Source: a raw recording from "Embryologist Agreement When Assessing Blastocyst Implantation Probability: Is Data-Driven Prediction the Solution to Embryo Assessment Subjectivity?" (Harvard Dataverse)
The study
The deposit holds 143 transmitted-light time-lapse recordings, each of one human IVF embryo. Its spreadsheets show that embryologists and a model graded the videos for implantation probability. Grades and outcome for this embryo are not given here. There are no treatment or control groups.

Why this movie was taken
It is one recording of many, collected for grading and not chosen for any event, so it may be uneventful. One living embryo lies in a round culture microwell of a time-lapse incubator (type inferred: EmbryoScope); the large ring is the well wall. Grey is label-free transmitted light at one focal plane; there is no marker. No stimulus or treatment is recorded; insemination method and culture conditions are unknown. 469 frames, about 15 min apart, run from 1.8 h to 118.9 h on the instrument's clock (zero inferred: insemination); frame 100 = 26.6 h, 200 = 51.6 h, 300 = 76.6 h, 400 = 101.7 h. The 686 source frames were resampled to even steps, and a final part with no embryo in view was cut. Printed labels are blanked. Pixel size is not recorded. The compressed video was shrunk to 360 px, with one fixed contrast and no registration; abrupt whole-field shifts in position, focus or brightness are probably instrumental.

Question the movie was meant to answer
What does this embryo do over the recorded time, and when do any visible changes occur?

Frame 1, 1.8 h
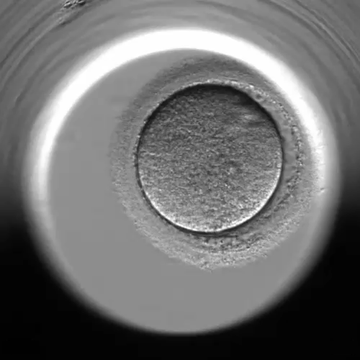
The system is a human egg at the very start of development: one large cell inside the zona pellucida, the glycoprotein coat that admits sperm, helps block extra ones and later holds the dividing cells together. After a sperm fuses, calcium oscillations normally release the egg from its metaphase II arrest. It then extrudes a second polar body and builds two pronuclei, one around each parent's chromosomes. In other human embryos, first cleavage follows at roughly a day, the embryo's own genome takes over mainly around the 4- to 8-cell stage, and compaction and a fluid-filled blastocyst come on days 4 to 5. The recording asks how far this embryo gets along that path, and when, with no perturbation.

At 1.8 h the egg is still a single, undivided sphere with an intact, smooth edge and evenly granular cytoplasm, the texture of its organelles and stored maternal supplies. It nearly fills its thick zona, leaving only a narrow perivitelline space, wider and speckled with granular material along one side. No pronuclei are visible, as expected this early, and I cannot identify a polar body with confidence; a smoother patch near the cortex is ambiguous. Fertilisation therefore cannot yet be confirmed from this frame, though the egg looks intact.

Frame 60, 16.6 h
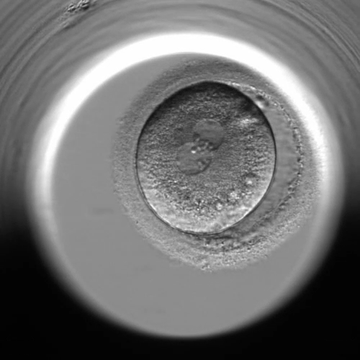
The egg has been fertilised and is now a zygote with two pronuclei, which settles the question left open at 1.8 h. One pronucleus is discernible near the centre by about 6.3 h, and by 8.8 h a second lies beside it. In other mammalian zygotes with sperm-derived centrosomes, microtubules and dynein draw the pronuclei together; here they first come into view already close together, so that journey is not seen.

By 16.6 h the pronuclei remain intact and touching, with nucleolar precursor bodies clustered at their interface. Those in one pronucleus were more scattered at 9.3 h, so this alignment developed gradually. Chromatin often gathers with these bodies, perhaps readying both genomes for a shared first mitosis. Granular cytoplasm has drawn back from part of the cortex, leaving a clearer rim, probably as organelles move inward along microtubules.

The zygote has become slightly oval, with a wider perivitelline space on one side. A small body in that space looks larger and more refractile from about 5.1 h than before, so it may be a polar body, but focus could contribute and I cannot count two. A small ring-like inclusion lies near the cell centre at 2.8 h, drifts outward to the cortex by about 5 h and never joins the pronuclei, so it is probably a vacuole or organelle cluster.

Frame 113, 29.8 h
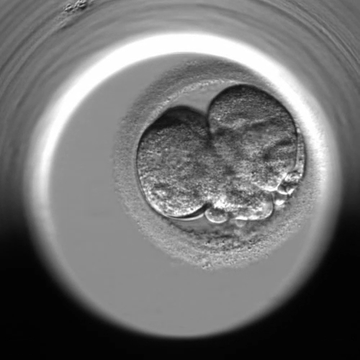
The zygote goes through its first mitosis and cleaves, though untidily. Its cortex starts to bulge at about 21.6 h and is ruffled and shedding small blebs at 22.8 to 23.3 h, probably from actomyosin contraction or weak membrane-cortex attachment, then smooths again. The pronuclei stay intact and touching through 23.6 h and are gone by 23.8 h. By 25.3 h the cell is smooth and round with evenly spread granules and its clear rim gone. This fits CDK1-driven envelope breakdown and cytoplasmic reorganisation around a spindle, which is not resolved here.

Division begins abruptly about 2 h later. Between 25.6 and 26.1 h the cell contracts to a smaller round profile ringed by a collar of out-of-focus cytoplasm, as if it were constricting partly along the viewing axis. Blebs line one side from 26.3 h, a furrow is clear in profile at 27.1 h, and by 27.6 h the embryo shows at least three lobes and a ragged fragmenting edge. By 29.8 h two large lobes dominate, with a deep cleft between them, but one is creased and bordered by blebs or anucleate fragments. Some lobes may have been transient furrows that relaxed, or a third cell may be hidden; multipolar division is possible. One focal plane and no visible nuclei leave the cell count uncertain.

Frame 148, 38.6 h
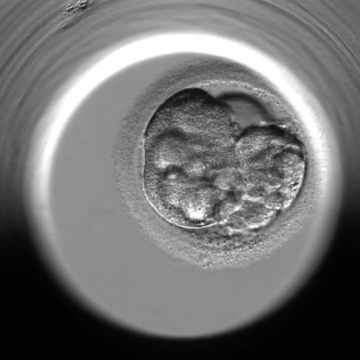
The embryo first settles into an uneven interphase arrangement, then probably begins its second cleavage round. By 31.3 h the creased region has rounded into a large blastomere, with a much smaller granular body pinched off beside it, so some of the earlier lobes were passing furrows. That body keeps a rounded outline through 37.1 h and then crumples; it could be a small blastomere or a large anucleate fragment, and no nucleus settles which. A faint smooth disc in one large cell at 32.8 h may be a re-formed nucleus.

Change is slow until about 35.3 h, when one large cell comes to overlap its neighbour and takes on a strikingly round outline, which it holds through 38.3 h. Mitotic rounding, in which cortical tension stiffens the cell around its spindle, could contribute, but nearly 3 h is probably long for one mitosis, so part of this may be a relaxed cell lying over another. Between 38.3 and 38.6 h, within one frame, the layout changes abruptly: new clefts and lobes appear, one side is crowded with small bodies, and a smooth arc lies out of focus. About 12 h after the first furrows, this fits a second division with further fragmentation, although cells rolling within the zona could contribute. Overlap prevents a reliable count.

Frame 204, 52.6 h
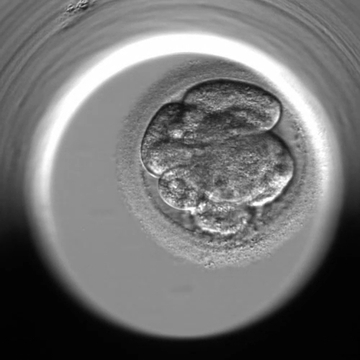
The embryo completes its second cleavage, then rests before rearranging again. By 40.8 h the transitional lobes of 38.6 h have resolved into at least three large, smooth-edged blastomeres, with a further curved edge behind them and small bodies alongside. This supports the earlier reading of division rather than simple rolling. It is probably near the four-cell stage, though overlap and possible fragments prevent a firm count.

From 43.3 to 47.8 h the cells barely move, consistent with a shared interphase of DNA replication and growing embryonic transcription, neither visible here. A small sharp ring among them is probably a vacuole; it looks too small for a nucleus.

The quiet ends by 50.3 h, as a granular body bulges out at the embryo's margin. Between 51.1 and 51.3 h a broad lobe suddenly replaces the small ones on one flank, and by 51.6 h a sharp cleft separates it from a smaller rounded body. By 52.6 h the broad blastomeres have shifted and flattened against one another. So quick a change suggests that a third, asynchronous division is beginning, although a cell rolling into view would look similar and no nuclei are resolved. Distinct boundaries argue against compaction.

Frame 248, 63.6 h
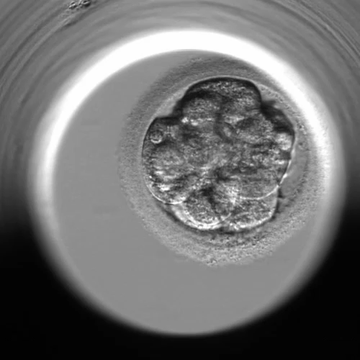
The embryo most likely goes through its third cleavage round, as suspected at 52.6 h, splitting its cytoplasm among more, smaller cells without growing. The broad outer blastomere overlaps a neighbour at 54.3 h and keeps that shape until 56.1 h; by 56.6 h a narrow dome and a separate lobe have replaced it, and by 58.1 h several smaller lobes stand where the wide cells were. On the opposite side one cell is large, smooth and round at 60.6 to 61.3 h, then a deep cleft crosses that region by 61.6 h and smaller rounded cells lie there by 62.1 h. Such quick steps fit mitotic rounding and furrowing, staggered over several hours, although cells sliding or rolling also alter the view. The embryo is probably near the eight-cell stage, but overlap and fragments prevent a count.

By 63.6 h the blastomeres pack closely and one flank is straighter, perhaps from early cadherin adhesion and cortical tension. Arcs and notches still mark individual cells, so this is not compaction. A small vesicle visible at the margin from about 53.8 h could be a fragment or polar body. A sharp ring in one peripheral cell, visible from 56.6 h, again looks like a vacuole.

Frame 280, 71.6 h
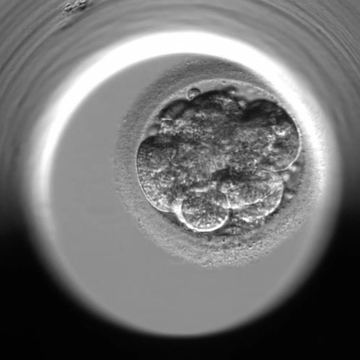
The embryo stays in cleavage, with loosely joined blastomeres that keep reshaping, and probably enters another set of staggered divisions near the end. The flank that was straight at 63.6 h stays taut to about 65.6 h, bows out into rounded lobes with a notch between them by 66.4 h, and from 67.6 h has a smooth rim across much of it again. That weakens my suggestion of early adhesion there; the cells may simply have been wedged together or stretched.

From 66.4 to 68.9 h the arrangement otherwise changes little. By 70.4 h new small contours divide the lower part of the embryo, and the peripheral cell carrying the vacuole-like ring has shifted. By 71.6 h one marginal cell is conspicuously round, which fits mitotic rounding or a newly formed daughter, and the dome opposite has drawn back from the zona, leaving small vesicles in the space. The ring is still visible at 71.4 h, with a second oval outline beside it, but has faded by 71.6 h, perhaps having moved out of focus.

Central boundaries look blurred at 71.6 h, which could be overlap or the first tightening of contacts. Deep notches between outer cells mean compaction is not established.

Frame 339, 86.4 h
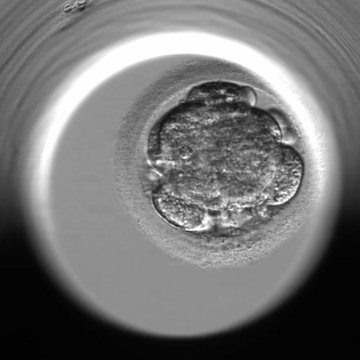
The embryo finishes another staggered round of cleavage and then compacts, the first clear compaction in this recording. The broad blastomeres of 74.1 h give way by 78.9 h to more, smaller rounded cells. The large cell bulging against the zona at 76.6 h is replaced by smaller domes, probably its daughters.

By 81.4 h central boundaries fade and the notches start to fill. By 86.4 h most cells form one smooth-edged mass, drawn away from parts of the zona. In other human embryos, rising actomyosin tension at the outer cortex drives this, while E-cadherin holds the contacts together; that probably happens here.

Compaction is partial and partly reversible. At 86.4 h at least three granular cells or large fragments lie outside the mass with sharp borders, alongside clear vesicles. The one on the flank had been nearly flush with the mass at 81.6 to 83.1 h and bulged out again from about 84.1 h, so it may have been pushed back out rather than never included. Outlying cells may be too weakly contractile or adhesive to stay, or could be late joiners. Elsewhere, excluded cells have been traced to abnormal early mitoses with large chromosome losses (PMC5575028), but neither ploidy nor nuclei can be seen here. A ring inside the mass resembles the earlier vacuole.

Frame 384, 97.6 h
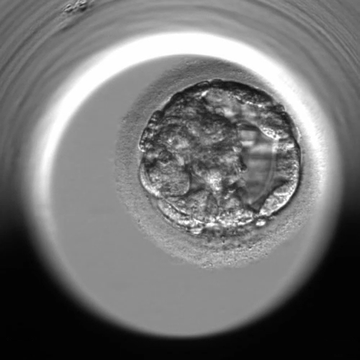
The embryo first draws its outlying cells in, then becomes a blastocyst by pumping fluid into an internal cavity. By about 87.6 h the border of the lower outlying cell has blended into the mass. The one at the flank stands out again, sharply bordered, at 90.1 to 91.4 h before it blends in by about 92.4 h, so at least some of these cells were late joiners. Small vesicles and fragments remain outside, pressed against the zona.

By 93.6 h cell outlines reappear within the mass. A narrow clear cleft opens just inside the outer cells at one side by 95.1 h, widens steadily, and by 97.6 h is a cavity bounded outwardly by a thin cell layer, with most cells crowded opposite. In other mammalian embryos, outer cells seal with tight junctions and Na⁺/K⁺-ATPase drives ions inward, with water following; small pockets between cells then merge. That probably happens here. The pressure likely stretches the trophectoderm and helps round the embryo against its zona, which is not clearly thinner. A compact inner cell mass is not yet distinguishable.

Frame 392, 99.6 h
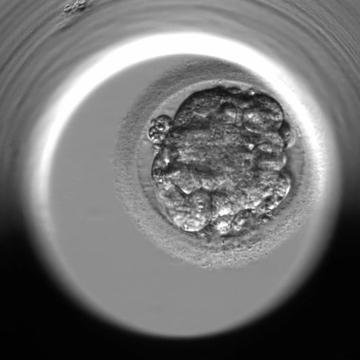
The young blastocyst extends its cavity, then abruptly collapses. At 97.6 h fluid occupies mainly one side. By 98.6 h clear spaces also open along the lower side of the central cell mass, and at 98.9 and 99.4 h the mass is bordered by fluid on two sides. Separate pockets are probably enlarging and joining, although cell movement through the focal plane could also reveal them.

From 99.1 h the outer cells beside the main cavity round up, leaving that wall lumpier and slightly withdrawn from the zona while the cavity still holds. By 99.6 h, one frame after 99.4 h, no cavity is visible, and the embryo has shrunk into a lobed mass with a wide perivitelline space and a cluster of vesicles left outside. That is too fast for reversed ion pumping. More likely the trophectoderm's seal failed and pressurised fluid escaped, while elastic recoil and actomyosin contraction rounded the cells. In mouse blastocysts, dividing trophectoderm cells can loosen junctions under tension; no mitosis is resolved here. The zona keeps its size and shows no breach, so this is not hatching.

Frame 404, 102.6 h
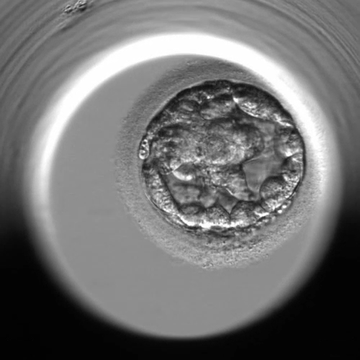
The blastocyst recovers from its collapse, resealing and refilling over about 3 h, far more slowly than the single-frame loss. This supports a sudden leak followed by renewed ion and water transport, and shows that enough outer cells survived to rebuild the barrier.

Closure comes first: by 100.6 h the notches between outer cells have largely smoothed and the embryo is rounder, with no clear cavity. Small clear spaces appear just inside the lower outer layer at 101.1 h, then at several sites by 101.6 h. At 102.1 h a thin partition, probably a stretched cell edge or contact, crosses the largest space. By 102.6 h that space is broader, probably as pockets merge, though smaller ones remain. Their pointed corners reach between bulging trophectoderm cells, probably where neighbours stay attached.

The embryo again nearly fills its zona, and the vesicle cluster is squeezed flat against it. A rounded central cell group could be the forming inner cell mass, but overlying trophectoderm could look similar.

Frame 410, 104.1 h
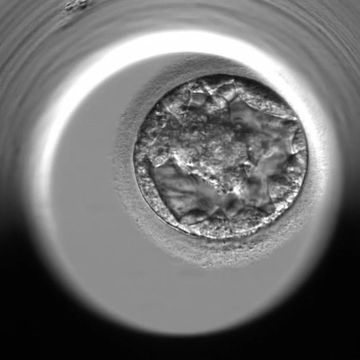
The resealed blastocyst keeps refilling and now expands beyond its size at 102.6 h, with no further leak. The outer layer therefore holds pressure while ion transport, probably still driven by Na⁺/K⁺-ATPase, draws in water. The lower pockets widen steadily and largely join into a broad space beneath the central mass by 103.6 h. Fluid also spreads along the mass's far side, and small clear spaces open between cells of the upper wall from 103.1 h. Faint streaks in the lower cavity are probably stretched cell edges or out-of-focus trophectoderm.

Pressure smooths the embryo's outline and closes the remaining perivitelline space, flattening the vesicle cluster out of view by about 103.6 h. Outer cells flatten somewhat, though several still bulge inward. The zona band looks narrower while its outer edge barely moves, perhaps early compression.

The central mass loses its rounded rim after 103.4 h and becomes ragged. That weakens my suggestion that the rounded group was a forming inner cell mass; overlying trophectoderm being stretched could explain it.

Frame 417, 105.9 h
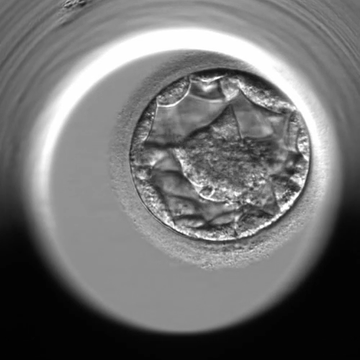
The blastocyst keeps pumping and widens by a few percent in diameter, with no leak, so the resealed trophectoderm is still holding pressure. New fluid now separates the central mass from the upper wall. The small spaces there are still modest at 104.6 h, join into a continuous gap by 104.9 h, then deepen steadily. Pressure probably pries apart the weaker contacts and merges pockets, leaving stronger adhesions as tethers. A pointed peak reaches the wall until about 105.4 h and then draws away, while a strand persists to the side wall.

The mass becomes narrower and sharper-edged, with fluid around much of it in this plane. That partly restores the possibility of a forming inner cell mass, but trophectoderm seen face-on, above or below the focal plane, could look the same. A small ring at its lower edge by 105.9 h may be a vacuole or vesicle. Upper trophectoderm cells now show clear, scalloped outlines, some bulging inward between thin arcs, so they are not yet fully flattened.

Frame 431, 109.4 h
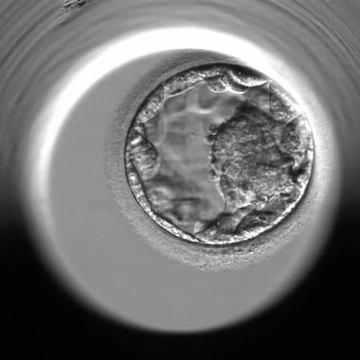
The blastocyst becomes clearly polarised: its pockets join into one large cavity, and the central mass gathers against one wall. That strengthens the case for an inner cell mass (ICM), the population that normally gives rise to the fetus, though overlying trophectoderm may still add to its apparent size.

The contact with the opposite wall gives way in steps. The broad strand of 105.9 h tapers by 106.4 h, is a fine thread between the mass and a junction of wall cells at 107.6 h, and no longer clearly spans the cavity by 108.9 h. It is probably a stretched membrane contact; similar cytoplasmic strings occur in other human blastocysts. Small beads collect at its ICM end from 106.4 h, perhaps retracted membrane, blebs or cell debris.

The pointed peak shortens and the mass rounds up, consistent with cohesion and cortical tension once tethers yield. The embryo widens by about 5% without leaking, so pumping continues. Trophectoderm flattens in places, but one side-wall cell still bulges inward.

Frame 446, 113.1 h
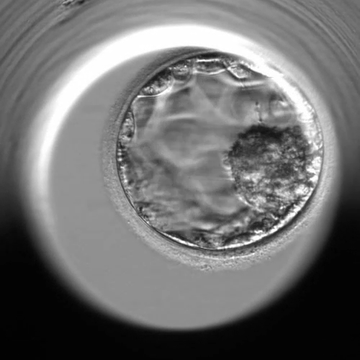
The blastocyst keeps expanding while its inner cell mass (ICM) gathers into a tighter, rounder mass against one wall. The embryo widens by roughly 8%, about a quarter more volume if spherical, with no leak, so the trophectoderm still holds pressure. The zona band is now narrower around much of the embryo, supporting the early thinning suspected at 104.1 h; no breach is visible.

The ICM's broad contact with the upper wall is drawn out into strands. Its shoulder becomes a pointed peak by 111.9 h, fine threads span the gap at 112.4 h, and a beaded strand remains at 113.1 h, probably stretched membrane. A short fine line also points from the ICM toward the far wall at 112.4 h. The mass shrinks in outline without visible cell loss, so cohesion, and overlying trophectoderm spreading aside, probably explain it. This strengthens the ICM identification.

On the opposite wall, a smooth, refractile cell rounds up beside the bulging cell by 110.1 h, stays round for about an hour and a half, then turns granular and flattens from 111.6 h. Mitotic rounding could explain that course, though a bleb is possible and no division is resolved. By 113.1 h that wall has mostly flattened, as expected under stretch.

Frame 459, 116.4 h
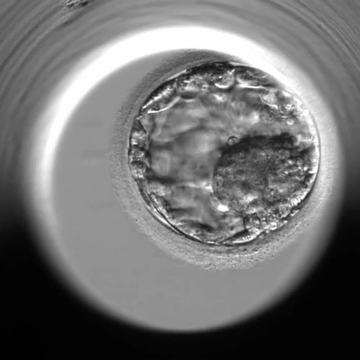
The blastocyst stops expanding and partly deflates, the first net shrinkage since it refilled. Its diameter holds until about 114.1 h, then falls in steps: small losses at 114.4 and 115.4 h, a brief partial rebound at about 116 h, and a sharper drop by 116.4 h, for a total loss of about 7%, or nearly a fifth of its volume if spherical. The cavity survives, so this is milder than the 99.6 h collapse; contractions below 20% of volume are called weak in other work (PMC10546075). A small leak or trophectoderm contraction probably outpaces pumping. The zona shrinks and thickens with the embryo, so its earlier thinning was at least partly elastic stretch. Wall cells thicken and bulge inward as tension falls.

The inner cell mass spreads into a broader, smoother outline, perhaps released from stretch, though overlying trophectoderm could contribute. Small blebs line its rim, and a larger rounded body starts to bulge from it by 114.1 h, is round by 114.6 h and appears separate by 115.4 h; it may be a bleb or an extruded, possibly dying cell.

A beaded strand still spans the gap to the upper wall through 115.9 h, and another thread crosses toward the far wall from 114.1 h.

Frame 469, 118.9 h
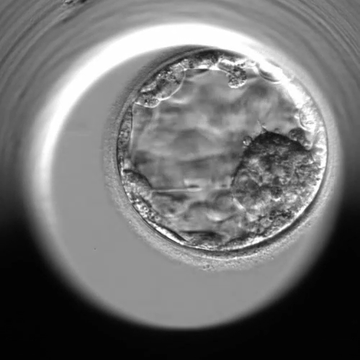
The blastocyst deflates once more and then expands again, ending the recording as an expanded, unhatched blastocyst. It regains a few percent of its diameter by 116.9 h, drops again by 117.1 h to its smallest size since the earlier maximum, about 9% below it, and stays there at 117.4 h. It then grows quickly, widening by about 11% in an hour and a half, roughly a third more volume if spherical, and by 118.9 h it is about back to its earlier maximum. Repeated loss and rebound suggest brief leaks or contractions of the trophectoderm, with ion pumping, probably aided by resealing, winning in the end. The zona thins without a breach, and one side wall flattens, while several upper trophectoderm cells still bulge inward.

Stretch tests the remaining tethers. The thread to the upper wall is clear at 116.9 h, but by 118.1 h only a short spike remains evident on the inner cell mass, so it probably snapped or left focus. The opposite strand stays, drawing a wall cell into a cone by 117.9 h, which suggests tension; by 118.9 h it is thinner and harder to follow near the inner cell mass. A granular body hangs from the upper wall from about 117.6 h, perhaps a bulging or dying cell. The inner cell mass narrows again, supporting stretch-dependent shape; its lineages cannot be distinguished.

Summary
A fertilised human egg divides its stored cytoplasm into smaller cells, seals the outer ones into an epithelium and inflates a cavity that separates trophectoderm from inner cell mass. This embryo shows two pronuclei by 8.8 h, which vanish between 23.6 and 23.8 h. It starts to cleave at about 26 h and untidily, reaching at least three lobes by 27.6 h, with fragmentation, then probably divides again around 38–41 h and 51–62 h. Later rounds are staggered. Compaction is clear but partial by 86.4 h, and some outlying cells join by about 92 h, one of them after bulging out twice. A cavity is evident at 95.1 h, probably filled by Na⁺/K⁺-ATPase-driven ion transport with water following. The blastocyst collapses within one frame at 99.6 h, refills by about 102.6 h and expands, its separate pockets merging while the central mass gathers against one wall by 109.4 h. It partly deflates in steps between about 114 and 117.4 h, then re-expands. At 118.9 h it is an expanded blastocyst inside a thinned, unbreached zona.

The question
The movie answers this partly: clearly for the course of development, less so for individual divisions. The embryo progresses from one undivided cell (1.8 h) through cleavage (52.6 h) and partial compaction (86.4 h) to cavity formation (95.1–97.6 h), collapse (99.4–99.6 h), recovery (102.6–105.9 h) and an expanded, unhatched blastocyst (118.9 h). Pronuclear timing, first cleavage, cavitation and collapse are bracketed by frames. Exact cell numbers, and therefore times for the second and later cleavages, are not, because one focal plane shows overlapping cells and fragments without resolved nuclei. Causes, ploidy and implantation potential cannot be read from this movie.

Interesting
1. The blastocyst collapses within about 15 min but needs about 3 h to refill, then later deflates only partly and in at least two steps. Wall cells beside the cavity round up about 30 min before the collapse. This suggests barrier failure, then resealing. I am confident of the asymmetry, not of the mechanism. Faster imaging of junctions and mitosis, with a fluorescent dextran leak assay, could test it.

2. Strands link the inner cell mass to the walls; one toward the far wall draws a wall cell into a cone by 117.9 h and can still be followed most of the way at 118.9 h. They could be stretched contacts left when pockets merged, or active signalling projections. Tension is likely, signalling speculative. Membrane and actin imaging plus laser cutting would separate these.

3. Cells or fragments outside the mass at 86.4 h partly blend in later, after an irregular first cleavage that may have been multipolar. Late joining could rescue slow cells or bring abnormal ones in. I am moderately sure cells joined, unsure of their fate or ploidy. Lineage tracing with nuclear imaging and single-cell sequencing in donated embryos could test this.

